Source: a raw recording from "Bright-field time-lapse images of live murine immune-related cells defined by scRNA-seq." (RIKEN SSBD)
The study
Single live mouse cells were filmed in bright field (Nikon Ti2-E, 20x objective), then isolated by an automated cell picker and profiled by single-cell RNA sequencing, which gave each cell its type. One set covers three cell lines (T cell, leukemia, hematopoietic progenitor); the other covers primary peripheral blood mononuclear cells (CD4+ T, CD8+ T and B cells).

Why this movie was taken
It is one of many recordings in a collection that pairs label-free movies with sequencing-based cell types; it was not chosen for any event. It shows one primary B cell. No treatment, stimulus or control is recorded; medium, temperature and substrate are unknown. There is one greyscale transmitted-light panel in one focal plane; brightness is optical contrast and depends on focus, not a reporter. There are 30 frames, 1 min apart, from 0 to 29 min. The 32 x 32 µm crop (0.08 µm per pixel as shown, enlarged 4x from 0.32 µm per pixel) appears to be re-centred on the cell in each frame (inferred), so travel cannot be read from position. Any other cell in view is of unknown type. Contrast is fixed; no frames were dropped or averaged.

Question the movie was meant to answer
What do the shape, outline and internal texture of this B cell look like over 29 min, and do they change?

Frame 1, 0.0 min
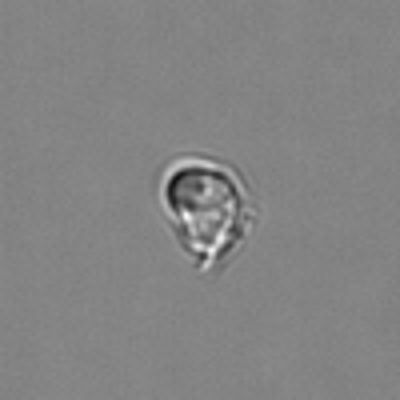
A B lymphocyte from mouse blood is mostly nucleus, wrapped in a thin rim of cytoplasm and a cortex of actin and myosin beneath the plasma membrane. In resting lymphocytes generally, ERM proteins tie that cortex to the membrane and keep the cell nearly round. When the cell polarizes, actin polymerization pushes a front outward while myosin II contracts the rear into a narrow tail, the uropod. The recording asks whether this unstimulated cell holds one shape and texture for 29 min or keeps remodelling its cortex; sequencing supplies its identity, and no label marks any molecule.

The B cell is already polarized. It is about 6 µm wide and 8 to 9 µm long, the size of a small, unactivated lymphocyte, with a broad smooth dome at one end tapering to a short pointed tail at the other. A small irregular protrusion or attached fragment sits on one flank near the tail. The dome probably holds much of the nucleus, and the dark spot in it could be a nucleolus or condensed chromatin, though focus could also produce it. The taper suggests a contracted or adherent rear, but one frame cannot separate a migrating cell from one tethered or deformed by handling.

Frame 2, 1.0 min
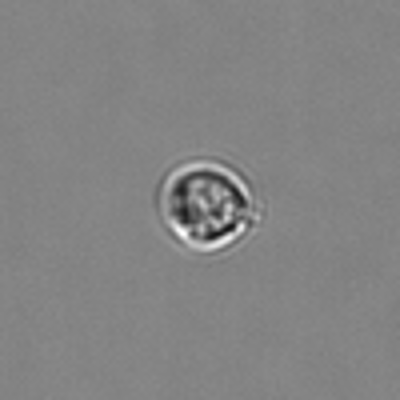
The B cell has lost its polarity within a minute, drawing in its pointed tail and rounding to about 7 µm across. This is roughly what the earlier teardrop would give if the same volume were redistributed, so swelling need not be invoked. Lymphocytes can remodel cortical actomyosin this quickly. Probably the rear let go of the substrate or lost its local contraction, and cortical tension, now more even around the cell, pulled the surface toward a sphere. A cell that rolled until its tail pointed along the optical axis would also look round, and one frame cannot exclude that.

The small flank projection persists where the rim is interrupted, so it is more likely attached to the cell than passing debris; whether it is a membrane protrusion or an adherent fragment is unclear. The interior now looks mottled, and the single dark spot is no longer distinct. Nuclear rotation or a focus shift could explain this, so it is not evidence of chromatin change.

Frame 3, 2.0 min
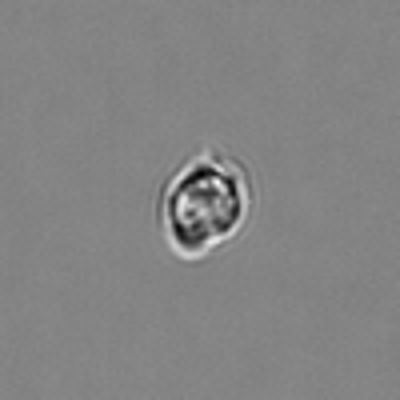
The B cell has broken symmetry again and shifted about 2.5 µm in a minute, measured against the fixed grain of the background, leaving a smooth, rounded lobe at its trailing end. It has stretched from about 7 µm round to roughly 6.5 by 8 µm. A shallow notch on one flank marks where the lobe meets the cell body. Because the body moved away from the lobe, the lobe is more likely a contracted or still-attached rear than a new front. A bleb, in which pressure pushes membrane out where the cortex is weak, would look similar at one frame per minute. Rolling of one fixed shape cannot easily explain the notched lobe, so active cortical remodelling is now the better reading.

A small spike projects from the leading end, about a quarter turn from the earlier flank projection. It may be a thin actin-rich protrusion at a new front; if it is the same structure, the cell rotated or cortical flow carried it there. The interior has rearranged too, but rotation or focus could account for that.

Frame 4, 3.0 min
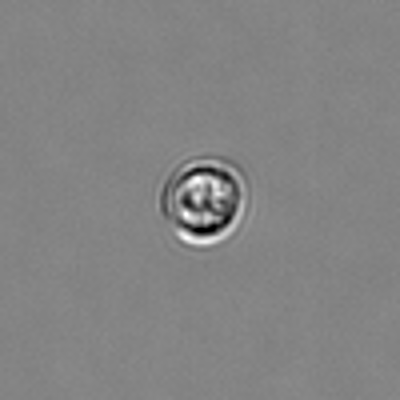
The B cell has withdrawn its lobe and rounded up again, to about 7 µm across, so the axis it began at 2 min did not last. The notch and the opposite spike are gone too. Its body shifted about 1.4 µm back toward the lobe's side, so it was probably pulled toward a part that had stayed attached, or its contents flowed into the lobe as cortical tension evened out. In other cells, blebs retract over 1 to 2 min (PMC4632591), so this short life also fits a bleb.

A shallow crescent, roughly 3 µm long and under 1 µm deep, now bulges from one flank near the former lobe and ends at a break in the rim. It may be a new bleb, a thin lamella or the lobe's remnant; its faint contrast suggests thin cytoplasm or an edge out of focus. An elongated cell tumbling end-on could also look round, though the crescent favours continued surface remodelling. The rearranged interior still cannot be separated from rotation or focus.

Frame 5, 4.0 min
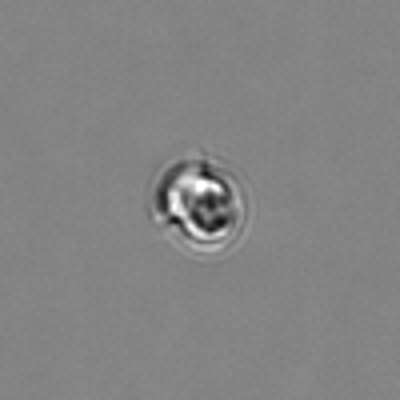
The B cell is pushing out a new front: the shallow crescent seen at 3 min has grown into a broad, smooth lobe about 4 to 5 µm across its base and 2 µm deep. The crescent therefore now looks more like the start of this protrusion than the remnant of the earlier lobe. A sharp notch at each edge of the lobe marks where it meets the body. There the cortex may still hold the membrane, or an actomyosin ring may be contracting.

Pressure-driven blebbing would explain the smooth dome and its abrupt edges. In other cells a single bleb usually expands within tens of seconds, so growth across two frames could equally mean repeated blebs or actin polymerization. The darkest internal structures lie in the body away from the lobe, so the bulky nucleus has probably stayed behind while cytoplasm filled the front. The rim's contrast has also changed, so a shift in cell height or focus limits any reading of nuclear texture.

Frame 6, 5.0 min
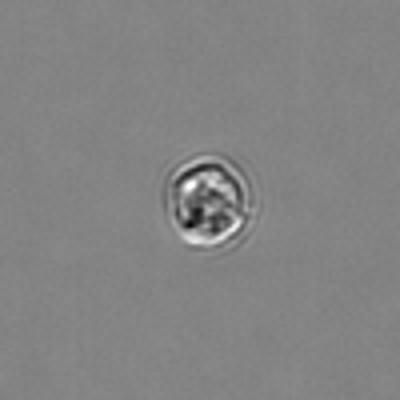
The B cell has rounded up again, so its second large lobe in three minutes has also failed to persist. The lobe and both notches seen at 4 min are gone, leaving a compact body about 6 by 7 µm. Probably an actin cortex reassembled under the lobe's membrane and myosin II pulled it back. The alternative, that nucleus and cytoplasm flowed forward into the lobe, is less likely: the body's centre moved about 1.5 µm away from the lobe and ended within 0.5 µm of where it had been at 3 min.

The outline is slightly angular, with a small point where the rim is interrupted on one flank, so cortical tension or attachment is probably still uneven. The point may be a retraction remnant or a new protrusion site. Alternating lobed and rounded shapes suggest cycles of cortical weakening and repair, although one-minute sampling cannot establish a period. Dark patches are now spread differently through the interior; nuclear rotation, cell rolling or focus could explain that.

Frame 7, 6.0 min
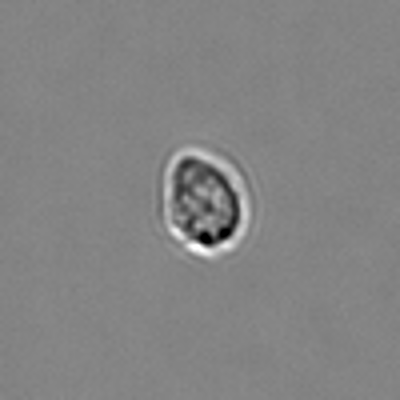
The B cell has elongated as a whole and moved, travelling about 4.7 µm in one minute with its broader end leading. The compact body of 5 min is now a smooth egg about 6 by 8 µm. The angular point on the flank has gone, and no notch separates a lobe from the body. The travel makes the narrow end the probable rear, drawn in by actomyosin contraction or held by an attachment. The nucleus fills most of a small lymphocyte, so it has probably changed shape or position too. The pace is within the range of B cells in lymph-node follicles, which average about 8 µm/min (PMC9627044), but fluid flow could also carry a weakly attached cell.

Two compact dark spots now sit just beneath the membrane at the broad, slightly angular end. They may be organelles or folds in the cortex; in migrating lymphocytes organelles often gather behind the nucleus, so their place at the leading end makes folds somewhat likelier. The whole rim also turned bright, indicating a shift in focus or cell height that could exaggerate the spots and the interior's more even texture.

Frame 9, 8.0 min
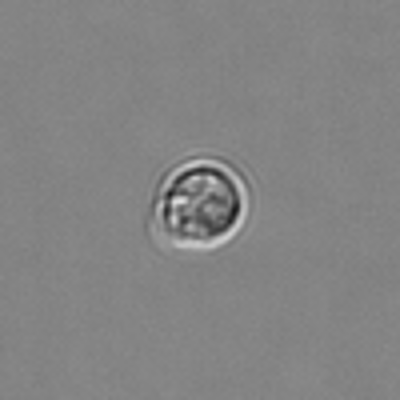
The B cell finished an outward excursion and then snapped or crawled back, rounding up as it returned. By 7 min it had moved another 2.4 µm in the same direction, and its trailing narrow end had sharpened into a tapered tip with a faint thread. A second small point stood out at the far end of one flank, with a nearly straight edge between them. Cortical tension stretched between two adhesions would draw such an edge, and the thread resembles a retraction fiber, as the trailing position of the tip also suggests. By 8 min both points are gone, the body is about 7 µm across, and it has moved about 7.3 µm back, roughly along the line of the thread, to within 1 µm of its 5 min place. Recoil on an attachment near that place would explain the return; a reversal of crawling could too.

The narrow end at 6 and 7 min was therefore the rear of the outward move. The two dark spots became a band along the edge and then faded, which weakens the organelle reading.

A faint crescent, under 1 µm thick, now lies outside the rim where the second point had been. Like the one at 3 min, it may be a starting bleb or thin lamella, or else membrane left from that corner.

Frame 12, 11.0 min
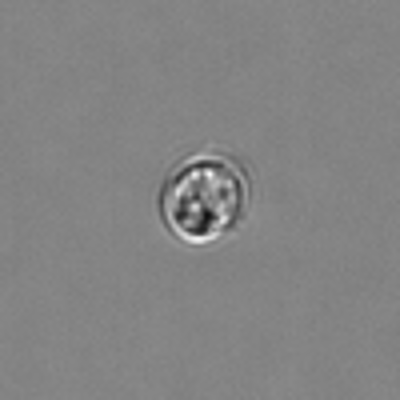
The B cell went through another polarized phase, moving about 1.9 µm toward a thin membrane band, and rounded up again within a minute. At 9 min it was a smooth dome ending in a flat face about 5 µm wide, edged by the striped band with a corner at each end. The band is probably a lamella or ruffle of folded membrane, seen partly edge-on, and the travel toward it suggests an actin-driven front; some of its stripes could be diffraction fringes. It arose near the 8 min crescent, which may have been its beginning.

By 10 min the band had been withdrawn, leaving an oval body with a small point on one flank and almost no further travel. By 11 min the cell is about 7 µm across and has moved some 2.4 µm in a different direction, largely away from the band's side, so this front did not hold.

Dark patches now gather at one end of the interior, possibly organelles beside an off-centre nucleus. The rim's contrast changed too, so focus or rolling could produce the same pattern.

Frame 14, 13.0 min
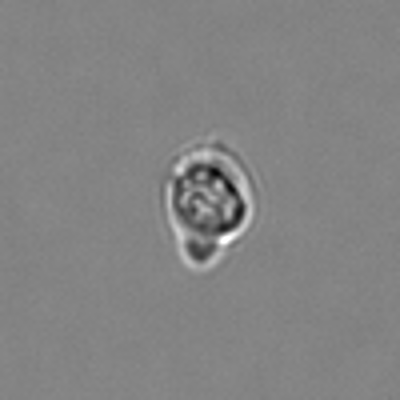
The B cell has set off on a second excursion, moving about 4.7 µm in a minute and trailing its most sharply defined lobe so far, which brings it to nearly 10 µm long. At 12 min it was still compact, with an angular corner on one flank, a faint crescent on the other and small bright beads at the edge where the lobe would appear. By 13 min a tapered lobe about 3 µm wide and 2 µm long stands beyond a notched shoulder.

The cell moved almost directly away from this lobe, so it is probably a uropod or a rear still stuck to the substrate, with myosin II contracting the neck. In a crawling CD8+ T cell of the same collection, a smooth dark bulb of this kind trails in the same way. A coarsely textured, dark-edged body about 5.5 µm across, probably the nucleus, lies ahead of it. A blunt bleb could still look like this, and the lobe's smooth darkness may partly reflect a different height, so it need not be poor in organelles.

The dark patches of 11 min had already dispersed by 12 min, so they were probably not a stable organelle cluster.

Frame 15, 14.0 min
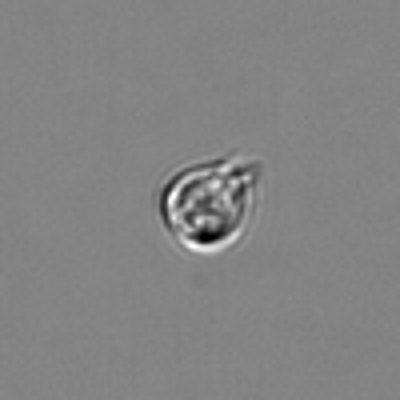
The B cell has drawn up its trailing lobe and taken a teardrop shape much like the one at 0 min, about 9 µm from tip to dome. The tapered lobe of 13 min is gone and a smooth, broad dome occupies that side. The body's centre moved about 1 µm further away from the lobe's side, which fits a rear being pulled into the body better than a body flowing into the lobe.

A pointed, wrinkled tip has formed roughly opposite, within about 60 degrees of the direction of travel. It could be a narrow ruffle at the front, where actin folds a thin sheet of membrane; a faint irregularity at that end at 13 min may have been its beginning. A contracted tail would look similar, and the tip's shape alone does not decide between them. Rolling could also have changed its direction.

A dense dark band now lies beneath the dome's membrane. It could be the nuclear edge or packed cytoplasm left from the retracted rear, though the uneven rim contrast suggests a tilted or defocused surface contributes.

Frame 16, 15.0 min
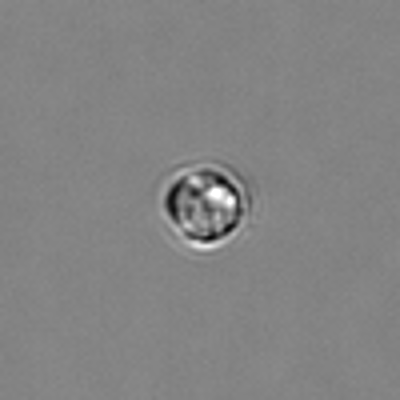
The B cell has ended its second excursion, collapsing its teardrop into a near-sphere while moving about 6.6 µm back, to within 1 µm of its 12 min place. As between 7 and 8 min, rounding and return came in the same minute. Probably whatever held the outer end let go and the cell recoiled on an attachment nearer its starting place, or crawling reversed; fluid flow could also carry a loosely held cell. The tip now trailed, so it did not go on to lead the cell outward. It is gone, apart from a faint arc outside the rim near its old position, which may be leftover membrane or a diffraction fringe.

The cell now looks only about 6 to 6.5 µm across, with a smaller projected area. It need not have lost volume: the teardrop was probably flatter against the substrate and the round cell taller, although focus also shifts the apparent edge.

Two bright patches lie inside the rim on the side where the tip was. They could be retracted, folded cortex or organelles, but a rounder cell also focuses light like a lens. The dense band under the dome has given way to a patchy dark rim, so it was probably not a stable structure.

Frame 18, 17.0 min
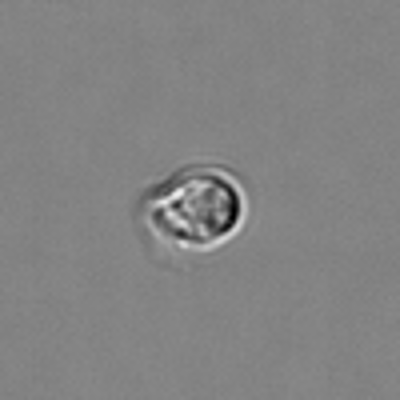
The B cell has broken symmetry again, moving about 2.2 µm toward a new narrow projection and then tapering that whole side. At 16 min the projection, about 1 to 1.5 µm wide, interrupts the rim of a body about 7 µm across. By 17 min the cell is about 8 µm long, its other end is a smooth dome, and a faint veil reaches 1 to 2 µm beyond the tapered end.

The veil is probably a thin lamella, spread by branched actin and too thin to hold the nucleus or many organelles. Its low contrast fits a sheet better than a pressure-filled bleb, though membrane left behind or defocus could also look this way. The cell had moved toward this side, which supports reading the tapered end as the front; taper alone does not identify a rear.

The projection arose about a third of a turn from the 14 min tip, so it does not simply renew the old axis. The bright patches of 15 min shrank to one by 16 min, then vanished, favouring lensing or transient folds over stable organelles.

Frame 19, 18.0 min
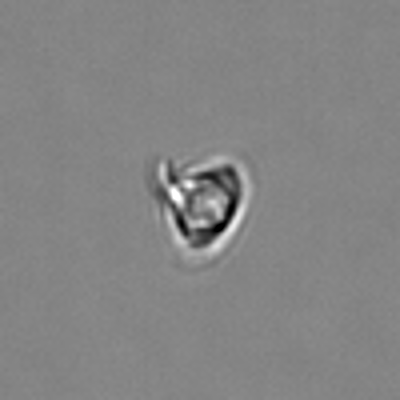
The B cell has begun a third excursion, moving about 3.7 µm in a minute and being drawn into an angular, roughly triangular shape. Its flanks are nearly straight, so cortical tension is probably pulling between a few corners rather than evenly around the surface. The cell moved obliquely toward the side where the veil had spread at 17 min. The veil is gone from its earlier position, either withdrawn or overrun by the body, so it was at most a short-lived leading sheet.

A narrow projection about 1.5 to 2 µm long stands at one corner, on the side that was tapering at 17 min but now off the line of travel and slightly behind. It could be an anchored tail or a ruffle seen edge-on, folded back as the cell turned. Bright spots at its base are probably folded, thickened cortex focusing light.

A rounded, paler region about 3.5 to 4 µm across sits inside darker bands, with pockets in the other two corners. It may be the nucleus, with cytoplasm in the corners, but it is small for a lymphocyte nucleus, and tilt or lensing could produce the same bands.

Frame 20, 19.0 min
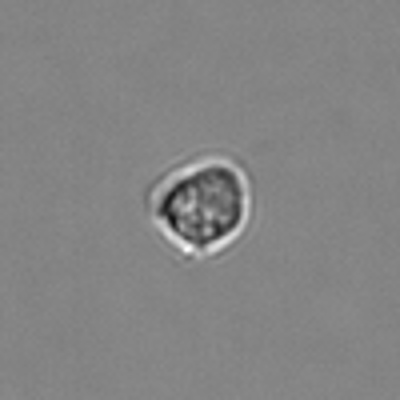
The B cell has moved about 2.7 µm further and relaxed from its triangle towards a rounder body about 7 by 8 µm, but its cortex has not evened out. The narrow projection of 18 min is gone, along with the bright spots at its base, and the side away from the direction of travel has rounded into a smooth dome. Probably the projection was retracted or folded back as local contraction eased or an attachment released, so it was not a lasting uropod.

Two small corners remain, joined by a nearly straight edge about 4 µm long, which faces the direction of travel. One lies close to an 18 min corner and may have persisted; the other may be the remnant of the projection's base. The edge could be a flattened leading margin or cortex stretched between two weak attachments, and no thin membrane sheet is visible along it.

The pale, rounded region I suggested might be the nucleus has given way to scattered mottling, which makes lensing or tilt by the deformed cell the likelier explanation. The more uniform bright rim indicates a change in focus or cell height, so the mottling says little about chromatin.

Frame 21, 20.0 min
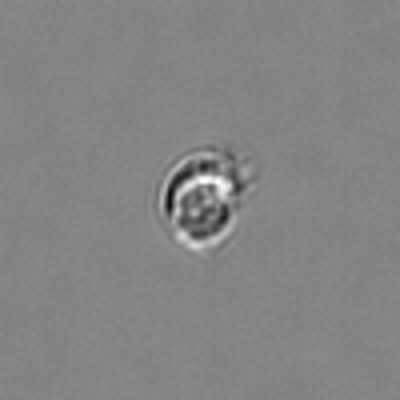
The B cell has turned back, moving about 4.4 µm toward its former start with a small frayed projection near its leading side, and split into two visible domains. A rounded, mottled region about 4.5 µm across now lies beside a smoother cap up to 1.5 µm deep, along the flank and dome that were continuous at 19 min. The sharp arc between them may be an old cortex left behind as membrane lifted off it, as happens beneath blebs in other cells, with cytoplasm filling the cap. However, the cell as a whole looks smaller than at 19 min, so the cap is not simply added to an unchanged body. The arc could instead be the nuclear edge, a constriction, or a lobe overlapping the body in depth, and tilt would strengthen its contrast.

The frayed projection, about 1 to 1.5 µm long, emerges where the cap meets the flank, within about 30 degrees of the direction of travel. It is probably a ruffle or folded membrane at a new front. The straight edge of 19 min, now on the trailing side, has rounded off, so any attachments holding it have probably weakened.

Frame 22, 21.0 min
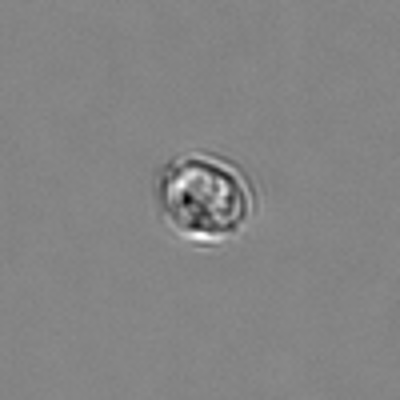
The B cell has moved about 3.4 µm further in the direction its frayed projection pointed and merged its two domains into one compact body about 7 µm across. This brings it back to within 2 µm of its 17 min place, completing a third excursion of about 6 µm. The sharp arc of 20 min is gone, and coarse mottling now reaches into the region the smooth cap occupied. If the arc was an old cortex left beneath lifted membrane, it has probably disassembled, letting organelles and perhaps the nucleus move into the cap. A relaxing constriction would look similar, and so would a cap that retracted. A nuclear edge should have lasted longer, so that reading is weaker unless rolling or focus has hidden it.

The frayed projection has been withdrawn or overrun by the advancing body, which supports reading it as a brief front. Its flank is now smooth and gently flattened, which suggests a more continuous cortex under tension there. The opposite end is flattened too, so tension is not yet even. The dark spot inside may be an organelle or condensed chromatin, but the changed rim contrast means focus could also produce it.

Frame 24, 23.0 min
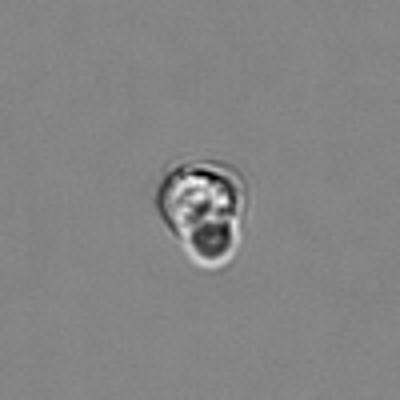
The B cell has polarized again, first extending a narrow, striped projection toward which it moved, then forming a large lobe at roughly the opposite end. At 22 min it was a teardrop whose projection, about 2 µm long, pointed almost exactly along its 2.7 µm of travel, with a dark zone beneath the opposite dome. The projection is therefore probably a leading ruffle rather than a tail. By 23 min it is gone, leaving only a small kink near its old position, and a smooth, rounded lobe 3 to 4 µm wide has emerged beside the former dark zone, making the cell about 8.5 µm long.

The lobe forms on the trailing side and resembles the one at 13 min, so it is probably a uropod-like rear bulb, squeezed out as myosin II contracts behind the nucleus. A pressure-driven bleb could look the same, and the cell moved only about 1 µm in this minute, too little to settle front and rear. A notch on one flank marks the neck, and the coarse texture stays in the body, so the nucleus has probably not entered. The lobe's opposite rim contrast suggests it lies at a different height, which could exaggerate its uniform darkness.

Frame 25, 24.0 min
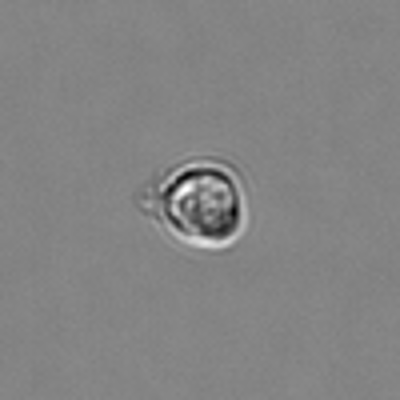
The B cell has merged its lobe back into a single body about 7 µm across and again carries a faint, frayed projection, 1.5 to 2 µm long, close to where the 22 min projection stood. The lobe and its notch are gone within a minute, like the 4 and 13 min lobes. The body's centre moved about 1.3 µm toward the lobe's side, so the body probably settled back onto the lobe, perhaps because the lobe was attached, rather than simply drawing it in. A smooth dark zone persists beneath the membrane on that side, while mottling fills the rest; cytoplasm may still occupy the zone.

The projection lies within about 25 degrees of its 22 min direction, so the axis of frayed end and smooth end has probably outlasted the lobe. It is probably thin, folded membrane at a front that keeps reforming, although the cell is not advancing behind it in this minute. The 23 min kink may be its remnant. Its low contrast fits thin membrane, but defocus could contribute.

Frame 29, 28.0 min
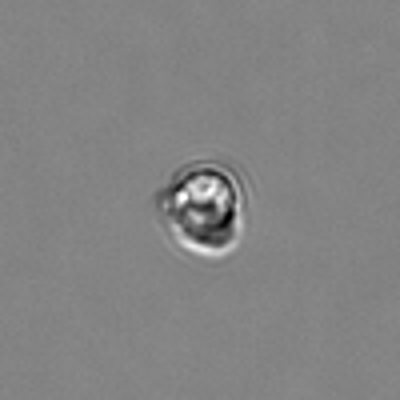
The B cell has almost stopped travelling, shifting no more than about 1 µm in any minute since 24 min, yet it has gone through another round of rounding and polarization on the same axis. By 25 min it had withdrawn the frayed projection and was nearly round. At 26 min a faint veil of membrane lay along the flank roughly opposite the dark zone. By 27 min the cell was about 8.5 by 6 µm, with a ragged, blunt end near the veil's position and a smooth, dark cap at the other.

The ragged end is probably a front of thin, ruffled membrane and the smooth cap a uropod-like rear, as the travel at 13 and 22 min suggested for similar ends; with so little movement now, this rests on appearance. At 28 min the cell is shorter, but a smooth lobe remains beyond a shallow notch, and a knobbly projection about 1 µm long sits on the opposite flank. Such repeated placement since 22 min suggests that polarity outlasts rounding, although a consistently brighter rim on the lobe side suggests optics exaggerate this asymmetry. Protrusion without progress could mean a rear that stays attached or a front that finds no grip.

The strong dark band across the body could be a constriction or nuclear edge, but lensing could also produce it.

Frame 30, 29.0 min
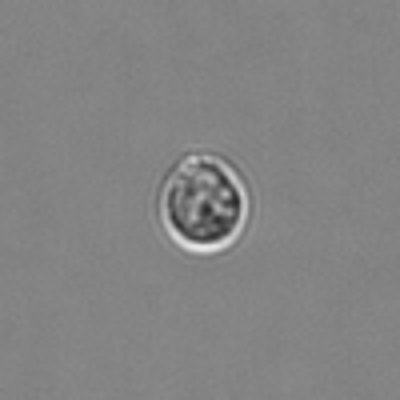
The B cell has merged its lobe into the body again and relaxed into a smooth egg about 6.5 by 7.5 µm, with no measurable travel. The notch and knobbly projection are gone. The lobe's side is now a broad dome, and the narrower end roughly opposite carries small bright beads along an interrupted rim. These are probably folds of membrane and cortex, perhaps the 28 min projection drawn in and shifted along the surface. This arrangement fits an axis surviving since 22 min, though rolling could mimic it.

The dark band across the body has dispersed into fine mottling, which favours lensing or a brief constriction over a stable nuclear edge; the brighter rim shows that focus changed too.

Over 29 min this B cell repeatedly lobed, tapered and rounded, without lasting swelling, fragmentation or division. It also moved: three excursions of 6 to 7 µm each returned to within about 2 µm of their start, and it ended about 2 µm from where it began. The reversibility suggests a living cell with active actomyosin that was held near one place or kept reversing. Its outline is informative only over time, and its texture says little about chromatin.

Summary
A resting B lymphocyte is mostly nucleus inside a contractile actomyosin cortex, so its outline reflects the balance between cortical tension, internal pressure and attachment. This cell never settled on one balance. It began as a teardrop with a narrow tail (0 min), rounded within a minute, and then alternated between compact and asymmetric forms. Smooth lobes stood out at 2, 4, 13, 23 and 28 min, each merged or withdrawn by the next frame. Thin, frayed or pointed ends appeared at 7, 9, 14, 16–17, 20, 22, 24 and 27 min. It ended as a smooth egg (29 min).

The crop follows the cell, but the fixed grain of the background shows that the cell moved. It made three excursions of about 6 to 7 µm (5–8, 12–15 and 17–21 min), each returning to within 2 µm of its start, and after 24 min it shifted no more than about 1 µm per minute. At 13 min the smooth lobe trailed; at 9, 16, 20 and 22 min the frayed ends led. Probably actin polymerization drove thin fronts while myosin II contracted uropod-like rears and restored rounding; none of these molecules was labelled. No lasting swelling, fragmentation or division occurred, which fits a living, active lymphocyte.

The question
The movie answers the question clearly for outline and only partly for texture. The B cell's shape changes repeatedly and reversibly, from about 6–7 µm across when compact to nearly 10 µm long when lobed. The teardrops at 0, 14 and 22 min, compact forms at 1, 5 and 15 min, notched lobes at 4, 13 and 23 min, and final egg at 29 min show this best. Internal texture also changes, from one dark spot (0 min) to scattered patches (5 min), two domains (20 min) and fine mottling (29 min). However, focus, cell height and rolling change it too, so it cannot be assigned to chromatin or organelles. One untreated cell cannot show what is typical of B cells.

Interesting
1. The cell appears to lead with thin, frayed membrane and trail a smooth bulb, the arrangement of lamellipodium and uropod in T cells (PMC2808253). A crawling CD8+ T cell in the same collection trails a similar bulb, and another B cell usually moves toward its frayed end. Confidence is moderate, because the 4 min lobe did not clearly trail and the cell barely moved after 24 min. Film F-actin, a membrane marker and the centrosome every 1–2 s; actin should fill the frayed end and the centrosome should sit behind the nucleus.

2. The cell left and returned to nearly the same place three times, with the main return often coming as it rounded up. A tether and recoil, or reversals of crawling, could explain this. Confidence is high for the displacement and low for the cause, because flow or stage motion may contribute. Track neighbours in the uncropped field and image contacts by interference reflection; blocking integrins should abolish tethered returns.

3. The cell remodels with no recorded stimulus. Serum factors, substrate contact or handling could provoke this, or it may be intrinsic. Two other B cells of the collection stayed mostly round while a third polarized repeatedly, so the behaviour varies between cells. Confidence is high that it remodels, but low about the cause. Compare many sequenced B and T cells on passivated and ICAM-1-coated surfaces, with and without serum or CXCL13.

